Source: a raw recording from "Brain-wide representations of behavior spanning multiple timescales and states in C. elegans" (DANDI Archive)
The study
The authors record calcium across the head neurons of freely crawling adult C. elegans while measuring locomotion and feeding, to ask how neurons represent behaviour, over which timescales, and how this depends on the animal's state.

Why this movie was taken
It is one recording of the collection, not chosen for its content; spontaneous behaviour, no stimulus. One young adult (NeuroPAL strain SWF702); a stage tracks the head under a spinning-disk confocal. Spots are neuronal nuclei, not identified here. Left: GCaMP (brighter with calcium) as recorded, turning with the head. Top right: GCaMP centred and rotated to hold the head roughly still. Bottom right: calcium-insensitive red nuclear markers, aligned alike; changes shared with this panel are motion or focus. 100 frames, about 0.6 s apart, 0 to 59.55 s (volumes 491-590 of 1600). Pixels 0.36 µm. Maximum projection over depth, so nuclei can overlap; lightly smoothed, fixed contrast, rigid alignment only, no bleaching correction; fast movement smears nuclei; the picture may be rotated or mirrored. Separately measured behaviour: reversals (backward crawling) at 15.1-22.3 s and 32.5-59.6 s, otherwise mostly forward; pharyngeal pumping 0 to 0.1 per s.

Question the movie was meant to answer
Which nuclei, if any, change GCaMP brightness independently of the red channel, when, and do the changes relate to crawling direction?

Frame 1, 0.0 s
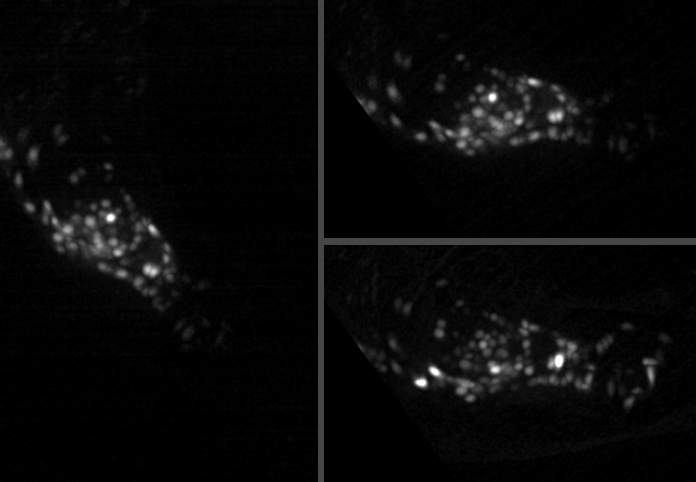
The head nervous system of this adult worm is built from ganglia packed around the pharynx, whose neurites meet in the nerve ring. GCaMP shows only the nuclei here, so the dark gaps among them probably include unlabelled neuropil and pharynx. The denser ganglia and the tapering, sparsely populated end suggest that the nose points away from the file of nuclei trailing off the main cluster, which is probably the retrovesicular ganglion leading into the ventral cord.

In other recordings, AVA and related interneurons rise in calcium during reversals, while cells such as AVB and RIB are more active in forward crawling. Because most worm neurons signal with graded potentials, nuclear calcium follows their activity as slow rises and plateaus lasting seconds. This recording tests which nuclei follow the switches between these states.

The worm is now in its forward period, about 15 s before the first measured reversal, with almost no pumping. One mid-ganglion nucleus outshines its neighbours in GCaMP without a comparably bright red counterpart, so it may hold high calcium or simply express more sensor. The bright pair nearer the nose lies beside a strong red signal, whereas the two brightest posterior red nuclei are modest in GCaMP. One frame cannot separate activity from expression; changes over time must.

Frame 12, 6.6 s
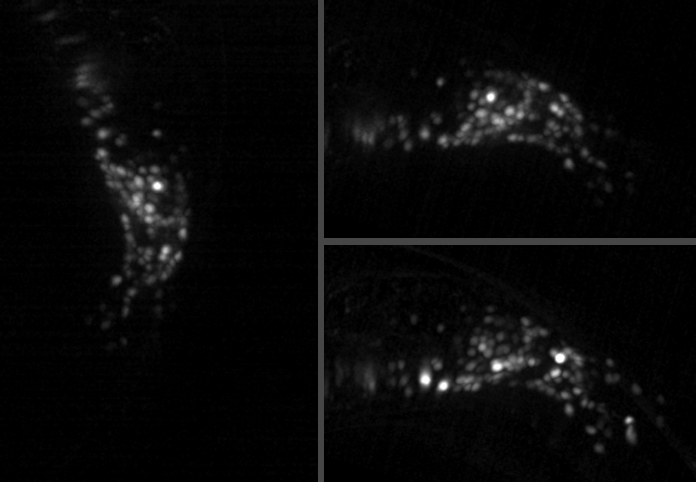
The worm is still in its forward period, and its head swings in undulatory bends. The head curves toward the side carrying the presumed ventral nerve file at about 1.2 s, is nearly straight by 3.6-4.2 s, then bends that way again, most strongly at 6.6 s. This is probably the anterior part of the crawling wave, in which head motor circuits alternate contraction of dorsal and ventral muscle. Both channels share the bending and the smearing at 2.4 s, so these are mechanical.

The brightest mid-ganglion nucleus stays bright through every posture, with no matching red signal. Steady calcium or high sensor expression could explain this, but a brief transient could not.

The bright pair nearer the nose looks weaker in GCaMP at 6.6 s than at 0.0 s, while its strong red neighbour persists. It was weaker when bent at 1.2 s and brighter again at 3.6-4.2 s, so it may follow head bending, although bending could also change how nuclei overlap. No sustained, population-wide calcium shift is visible.

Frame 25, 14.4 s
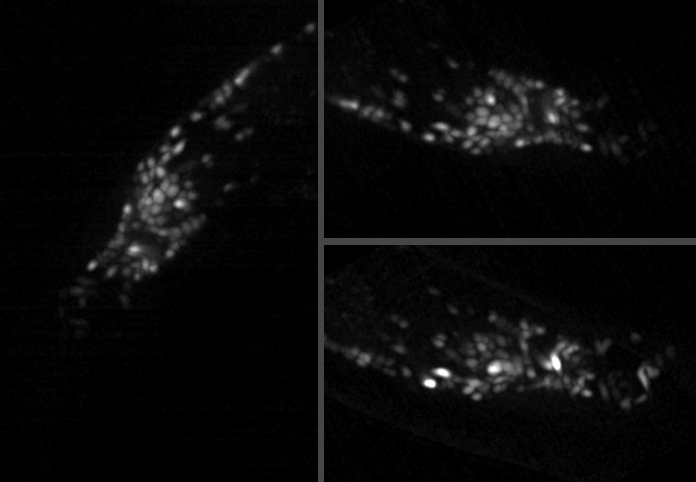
The worm is still crawling forward but slowing, from about 0.10 to 0.06 mm/s over the first 15 s, and its head bends with a rhythm of roughly 5 s. It curves toward the presumed ventral file at 6.6-7.8 s, straightens or bends slightly the other way at 9.0 s, curves back at 10.8-13.2 s and reopens at 14.4 s. The straighter phase at about 4 s fits this spacing, supporting a repeating locomotor wave. The file sharpens or blurs in both channels, so that change is movement or focus.

The bright mid-ganglion nucleus, about 9 µm from a strong red nucleus on the side away from the file, is at the top of the display until 10.8 s, apart from smeared frames, and then weakens, reaching its lowest levels at 12.6 and 14.4 s. The faint red signal at its position stays level, so its calcium is probably falling as forward drive wanes, some 3 s before the measured reversal. Staying low through the reversal would strengthen this.

GCaMP beside the strong red nucleus nearer the nose is about as bright in the bends at 7.2 and 11.4 s as in the straighter phases at 9.0 and 14.4 s. This argues against my suggestion that it follows bending.

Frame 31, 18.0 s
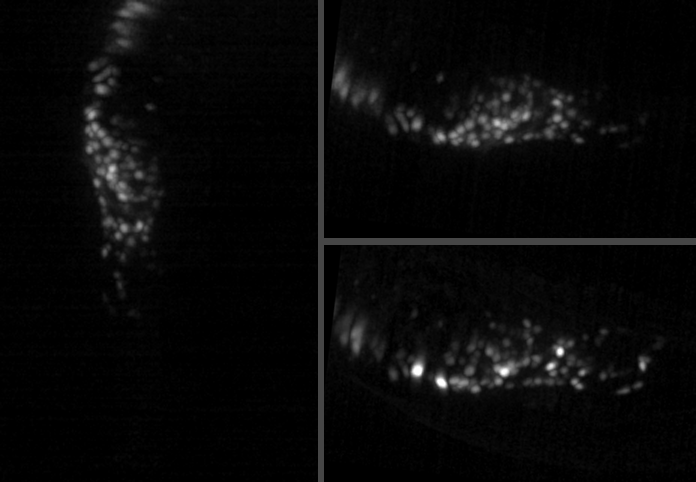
The worm switches from forward to backward crawling, with the measured reversal starting at 15.1 s. The head curls strongly toward the presumed ventral file at 15.6-16.8 s and is nearly straight by 18.0 s. By then the ganglia also look narrower in both channels, probably because the head rolled or tilted, so comparing single nuclei across that last step is risky.

The mid-ganglion nucleus that dominated during forward crawling keeps losing GCaMP: it is below half its earlier level by 16.2 s and about a quarter or less by 17.4 s. It still lies about 9 µm from the strong red nucleus on the side away from the file, and the faint red signal there does not fall with it at 15.0-16.2 s, before the apparent roll. This supports a real fall in calcium that began while the worm was slowing and was completed in the reversal, as expected of a forward-active neuron.

GCaMP beside the strong red nucleus nearer the nose also weakens after 15.0 s, while that red nucleus remains bright to 16.8 s, and it is still weak when the head straightens at 18.0 s. A reversal-linked fall is possible there too.

No nucleus yet shows a clear, sustained rise like that reported for AVA; overlap or fixed contrast could hide one.

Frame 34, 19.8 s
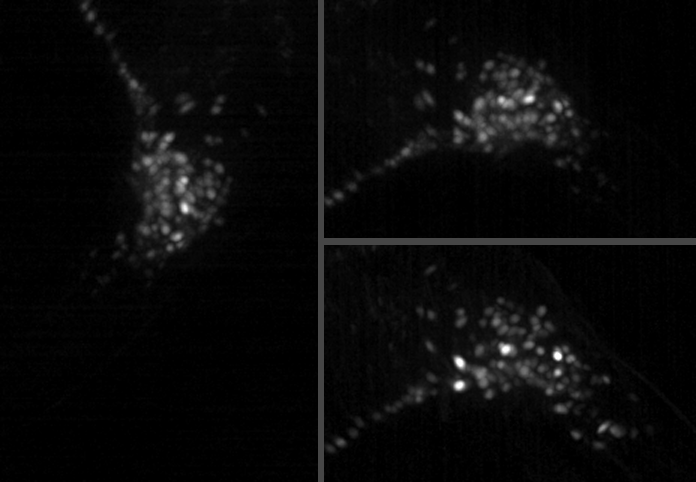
The worm is still reversing, and its neck swings from bending slightly away from the presumed ventral file at 18.0-18.6 s to a deep bend toward it by 19.8 s. This is probably the body wave of backward crawling passing through the neck. The head also seems to roll: the ganglia broaden, the file thins and scattered nuclei appear on the opposite side, while the two brightest posterior red nuclei go from lying in line to lying side by side. Both channels share these changes, so they are mechanical.

A different mid-ganglion nucleus, about 9 µm noseward of the strong mid-ganglion red nucleus, stands out in GCaMP from 18.6 s and brightens in each frame to 19.8 s, while the modest red there does not rise in step. Its calcium may be rising, or the roll may have uncovered it. The nucleus that dominated during forward crawling, on the side of the red landmark away from the file, stays dim. The two therefore change in opposite directions within this reversal.

GCaMP beside the strong red nucleus nearer the nose is visible again, weakening the proposed reversal-linked fall there.

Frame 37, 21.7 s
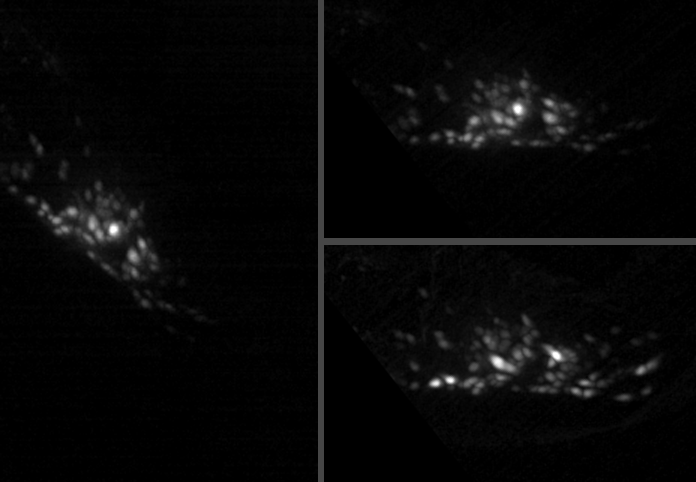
The worm is still reversing, about half a second before the measured end, and its neck unwinds from the deep bend at 19.8 s to nearly straight at 21.7 s, probably as the backward-travelling body wave moves on. The head also seems to roll back: the two brightest posterior red nuclei return from side by side to in line by 20.5 s, and the ganglia narrow in both channels by 21.7 s.

The mid-ganglion nucleus just noseward of a strong red nucleus can be followed throughout, and becomes the dominant GCaMP signal, reaching the display ceiling by 21.7 s without a matching red increase. Its persistence through unbending and rolling makes brief uncovering by the roll less likely and favours rising calcium late in the reversal, although overlap may add to it. The nucleus that dominated during forward crawling remains dim, so the balance between these two cells has inverted since the opening seconds.

Beside the strong red nucleus nearer the nose there are two GCaMP nuclei, one overlapping it and one toward the file. Both are bright at 20.5 s while the neck remains bent. The file-side one was barely visible in the opening forward crawl, so its calcium may also have risen, though the roll could have exposed it.

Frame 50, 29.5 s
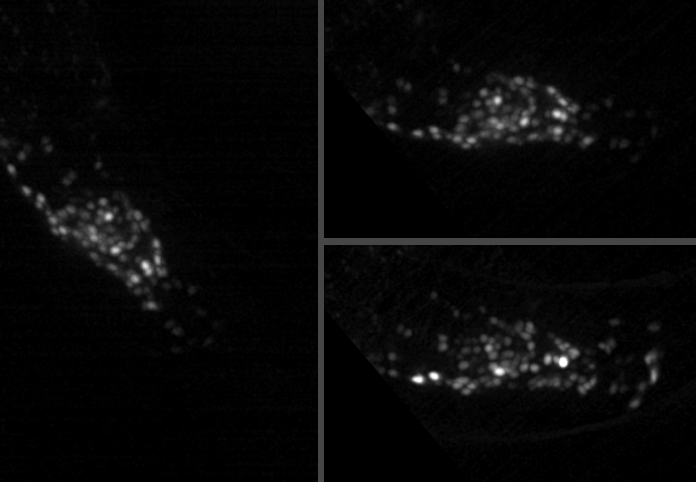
The worm resumes forward crawling after the measured reversal end at 22.3 s, and its head again sweeps from side to side. The neck is almost straight at 22.9 s, curves toward the presumed ventral file at about 24.7 s, straightens or bends slightly away by 26.5 s, curves toward the file again at 27.1-28.9 s and is nearly straight at 29.5 s; fast movement smears both channels at 23.5 s.

The mid-ganglion nucleus noseward of the strong red nucleus carries its high GCaMP from late reversal into forward crawling and holds it through these bends until about 28.3 s. By 29.5 s it is only about as bright as several neighbours, with no matching fall in the modest red there. Its calcium therefore seems to decay slowly, beginning several seconds after the reversal ended.

The nucleus on the side away from the file does the opposite. It is dim at 22.3 s, reaches about half its opening level by 25.3 s and roughly 70% by 29.5 s, while its faint red signal stays within its earlier range. It holds the same place relative to the red landmark as the nucleus that dominated before the first reversal, so it is most likely the same cell regaining calcium as forward crawling is re-established.

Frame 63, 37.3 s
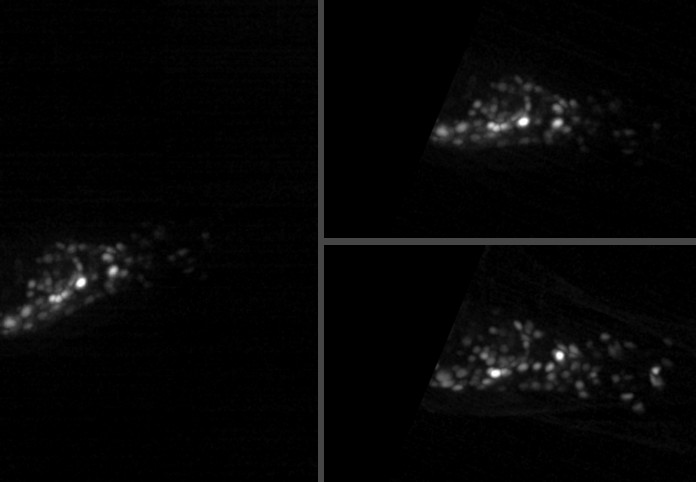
The worm goes from forward crawling into its second reversal, measured from 32.5 s. Its neck bends toward the presumed ventral file from 30.7 s, stays curved through 36.1 s and is nearly straight by 37.3 s, when the ganglia look narrower in both channels, suggesting some roll.

The nucleus on the side away from the file peaks at 31.9 s, close to its opening brightness, then loses about half its GCaMP by 34.3 s and is down to about a quarter by 36.1 s. The faint red there dips later and by less. It has now fallen around both reversals and recovered in the forward run between them, as a forward-active neuron should.

The mid-ganglion nucleus just noseward of the strong red nucleus wavers at a moderate level until 33.7 s, stands out from 34.3-34.9 s and dominates at 36.7-37.3 s, with no comparable red increase. This repeats the first reversal, when GCaMP rose there a few seconds after onset and outlasted the reversal, and favours a delayed, slowly decaying reversal-linked signal.

Of the two GCaMP nuclei beside the strong red nucleus nearer the nose, the file-side one is strong from 34.3 s while the overlapping one has weakened by 37.3 s. They do not behave as a unit.

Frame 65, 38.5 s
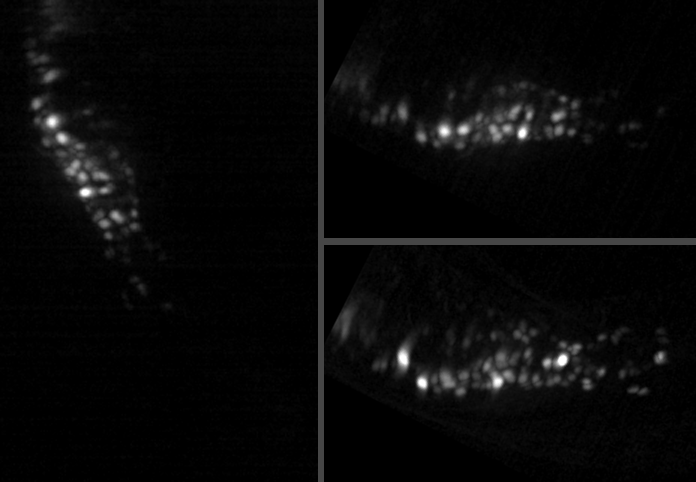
The worm keeps reversing while its head swings through roughly a right angle in 1.2 s. The neck now bends away from the presumed ventral file, probably as the backward-travelling body wave reaches the neck. The head also appears to roll: the ganglia become more compact and nuclei regroup in both channels, so these are mechanical changes.

The mid-ganglion nucleus just noseward of a strong red nucleus stays brightest in GCaMP through the swing, with only modest red signal. Its persistence supports a sustained high calcium signal during this reversal, rather than a product of one posture. The forward-active nucleus on the side away from the file remains dim.

Two posterior nuclei now stand out in GCaMP by 38.5 s, one near the file and one just noseward of it, and their red is only moderate. The same stretch of ganglion was in focus at about 30-33 s and during the first reversal, when nothing there was nearly as bright. A true calcium rise is therefore likely, although blur and the field edge hid the region at about 34-37 s, so the onset is not resolved.

The file-side GCaMP nucleus beside the strong red nucleus nearer the nose weakens while that red nucleus stays bright. Calcium may be falling with the bend, but the roll could have hidden it.

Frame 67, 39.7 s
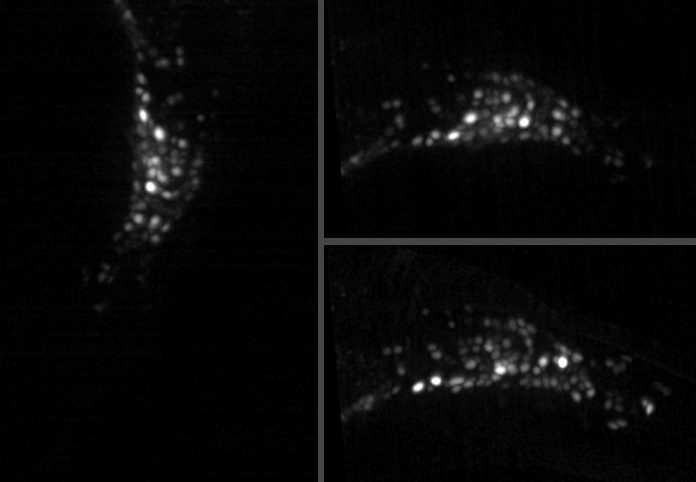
The worm is about 7 s into its second reversal. Within 1.2 s its neck passes from bending away from the presumed ventral file to a clear bend toward it, probably as the next half-cycle of the backward-travelling wave reaches the head. The ganglia broaden, scattered nuclei appear on the side opposite the file, and the two brightest posterior red nuclei go from oblique to aligned along the file. Both channels share the broadening and regrouping, so bending and roll explain them.

The mid-ganglion nucleus remains the brightest in GCaMP through both opposite bends, with no matching red increase, strengthening the case for sustained high calcium over a bend-locked signal.

Two posterior nuclei also stay bright in GCaMP with only moderate red. They nearly touch mid-swing, then separate, one along the file and one inside the ganglion, so overlap is an unlikely sole cause. A similar posture late in the first reversal, at 19.2 s, showed only ordinary GCaMP in this region, so fixed high expression is also unlikely; these cells have probably been recruited in this longer reversal. GCaMP beside the strong red nucleus nearer the nose stays moderate, without a clear further fall.

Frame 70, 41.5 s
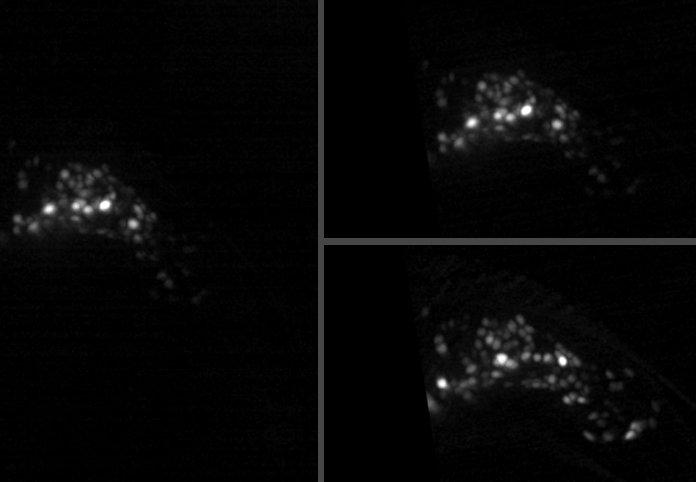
The worm is about 9 s into its second reversal, and its head curls further toward the presumed ventral file, most visibly noseward of the main ganglia. The strong head bend could be part of the reversal's body wave or the start of a turn, and the frames do not yet distinguish these. Nuclei regroup in both channels, so the head probably rolls as well.

The mid-ganglion nucleus remains brightest in GCaMP with only modest red, extending its sustained high signal to about 6.5 s. The posterior nucleus inside the ganglion also stays bright through the curl, whereas the one along the file blurs at 40.9 s and is dim by 41.5 s. Red at its position falls by about half at the same time, so defocus or the field edge explains most of this.

GCaMP overlapping the strong mid-ganglion red nucleus is also stronger than earlier in the reversal, perhaps a further cell being drawn in.

The file-side GCaMP nucleus beside the strong red nucleus nearer the nose grows stronger at 41.5 s without a matching red increase. This could be a calcium rise with the bend, or two neighbours overlapping; one frame is not enough to decide.

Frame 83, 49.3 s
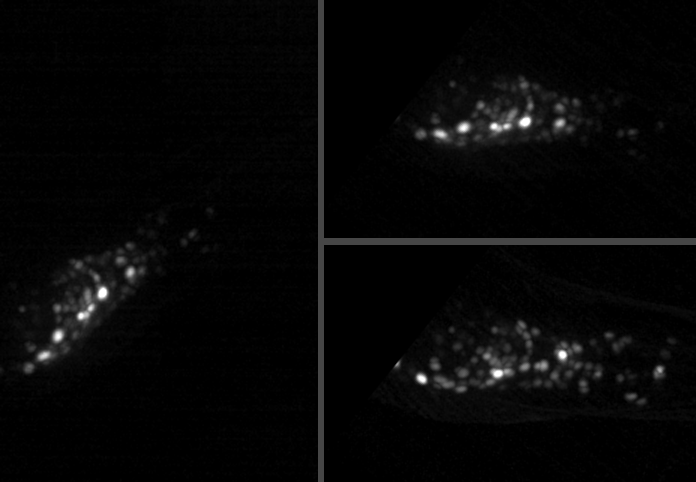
The worm keeps reversing, now for about 17 s, and its head goes on swinging in undulatory half-cycles. The neck unbends quickly around 42.7 s, smearing nuclei in both channels, is nearly straight at 43.9 s, bends toward the presumed ventral file from 45.7 to 48.1 s and straightens again by 49.3 s. The curl at 41.5 s therefore did not end the reversal, so it was more likely part of the backward-travelling wave than the start of a completed turn.

The mid-ganglion nucleus noseward of the strong red nucleus stays at the top of the GCaMP display throughout, with only modest red, extending its high signal to about 14 s across several bends. Because the display is clipped there, slow changes within this period cannot be read.

GCaMP overlapping the strong mid-ganglion red nucleus grows too, and by 49.3 s it is about a third brighter than in the similarly straight posture at 43.9 s. This suggests another cell whose calcium builds up during the reversal, though red at that spot is also clipped.

The posterior nucleus inside the ganglion stays bright. The one along the file is bright at 45.7 s, weaker at 46.9-48.1 s and stronger again at 49.3 s, and its red dips and recovers with it, so these dips are mainly posture or focus.

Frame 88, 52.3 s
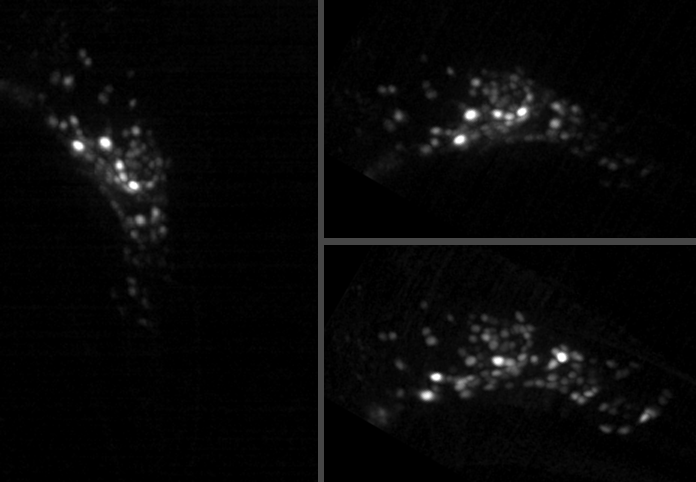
The worm keeps reversing, about 20 s in, and its head swings rapidly through more than a right angle. The swing smears nuclei in both channels at 49.9 s. The neck bends slightly away from the presumed ventral file at 50.5 s, is nearly straight at 51.1 s and curves toward the file by 52.3 s, probably as another half-cycle of the backward-travelling wave passes. Scattered nuclei also reappear opposite the file, and the two brightest posterior red nuclei become oblique, as they nearly did in the roll at 19.8 s.

The mid-ganglion nucleus stays bright in GCaMP in every resolved frame, without matching red, extending its high signal to about 17 s. GCaMP overlapping the strong red landmark beside it is again stronger than at the comparable bend away at 38.5 s, supporting a slow build-up.

The two posterior nuclei, just noseward of the bright red pair, remain bright from 50.5 s while nearly touching and then separating. The file nucleus's steadiness through this change makes posture or focus a likelier cause of its earlier dips than bend-locked calcium. Because this region showed no such brightness in the preceding forward period, sustained reversal activity is a better explanation for the pair than fixed high sensor expression.

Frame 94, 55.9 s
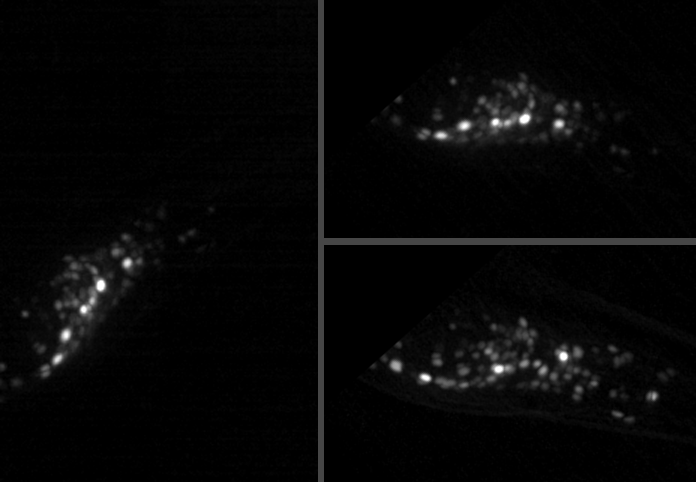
The worm keeps reversing, about 23 s in, as its body wave carries the neck through one more half-cycle. The neck bends more deeply toward the presumed ventral file from 52.9 s, stays curved through 55.3 s and is nearly straight by 55.9 s, while the whole head turns through more than a right angle. The ganglia narrow in both channels at that last step, probably through roll.

The mid-ganglion nucleus stays brightest in GCaMP with modest red, extending its high signal to about 21 s; it sits at the display ceiling, so only a large decay can be ruled out. GCaMP overlapping the strong red landmark beside it is now nearly as bright, having built up over this reversal.

The file-side GCaMP nucleus beside the strong red nucleus nearer the nose strengthens from 53.5 s and remains prominent after straightening, without a matching red increase. This may be a modest calcium rise within the reversal, although overlap could contribute. The nucleus overlapping that red landmark stays weak.

The posterior file nucleus dims during the bend and recovers at 55.9 s. Earlier dips also came with bends toward this side, but its red and nearby red nuclei fade and recover too, so focus or depth remains likelier than bend-locked calcium.

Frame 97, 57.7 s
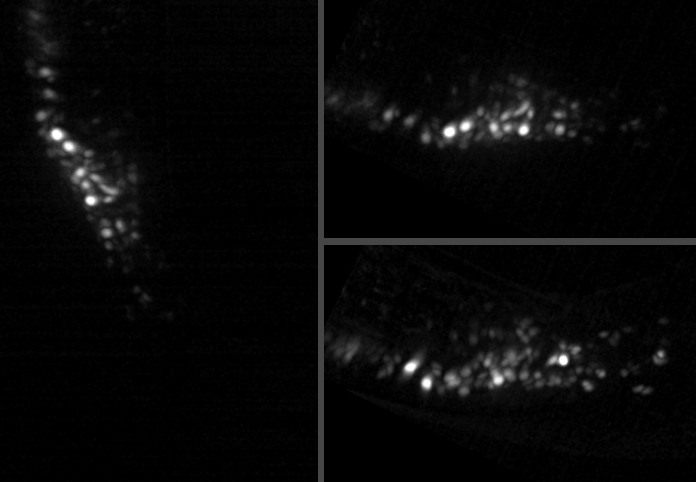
The worm is still reversing, about 25 s in, and the body wave now whips its head through more than a right angle. Movement is fastest around 56.5 s, when nuclei in the ganglia and neck streak in both channels while those nearer the nose stay sharp. By 57.7 s the neck bends away from the presumed ventral file, and nuclei regroup in both channels, suggesting roll.

The mid-ganglion nucleus stays bright in GCaMP throughout, with only modest red, extending its high signal to about 23 s. By 57.7 s the posterior pair looks as bright, but all three are at or near the display ceiling and cannot be ranked. No fall in its calcium is yet convincing.

The file-side GCaMP nucleus beside the strong red nucleus nearer the nose weakens abruptly between 56.5 and 57.1 s, though its red neighbour stays strong. A similar loss came with the bend away from the file at 38.5 s. Its timing with the roll favours changed overlap or a bend-linked signal, weakening my suggestion of a lasting rise within the reversal.

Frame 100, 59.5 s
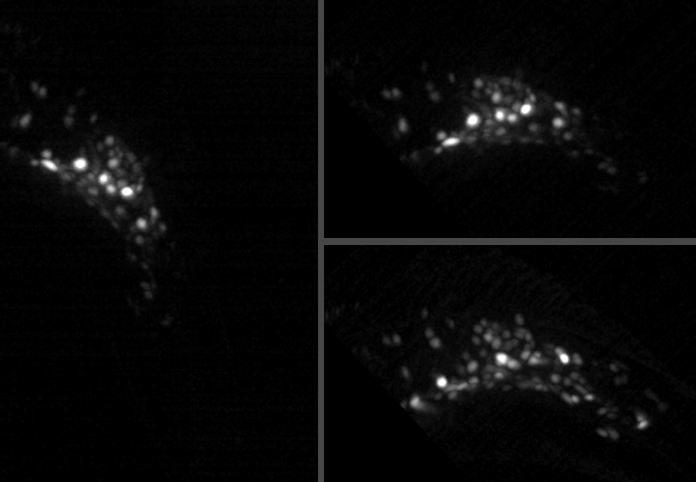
The worm is still reversing at the end of the clip, 27 s in, as another half-cycle of the body wave passes through its neck. The neck bends away from the presumed ventral file at 57.7 s, begins to bend toward it by 58.3 s and curves strongly toward it by 59.5 s. The ganglia broaden and scattered nuclei appear opposite the file in both channels, again indicating roll.

The mid-ganglion nucleus noseward of the strong red nucleus keeps its high GCaMP with modest red. Its high signal now spans about 25 s, making it the best candidate for reversal-linked calcium that rises late and outlasts the switch to forward crawling. The forward-active nucleus on the side away from the file has not re-emerged, as expected while the worm keeps reversing.

The posterior pair stays bright while separating, so overlap does not create its signal. GCaMP overlapping the strong mid-ganglion red nucleus is also high, so at least four nuclei now stand out here, more than late in the first reversal. The file-side nucleus nearer the nose recovers only in part as the neck bends back toward the file, which fits a loose link to bending better than one to direction.

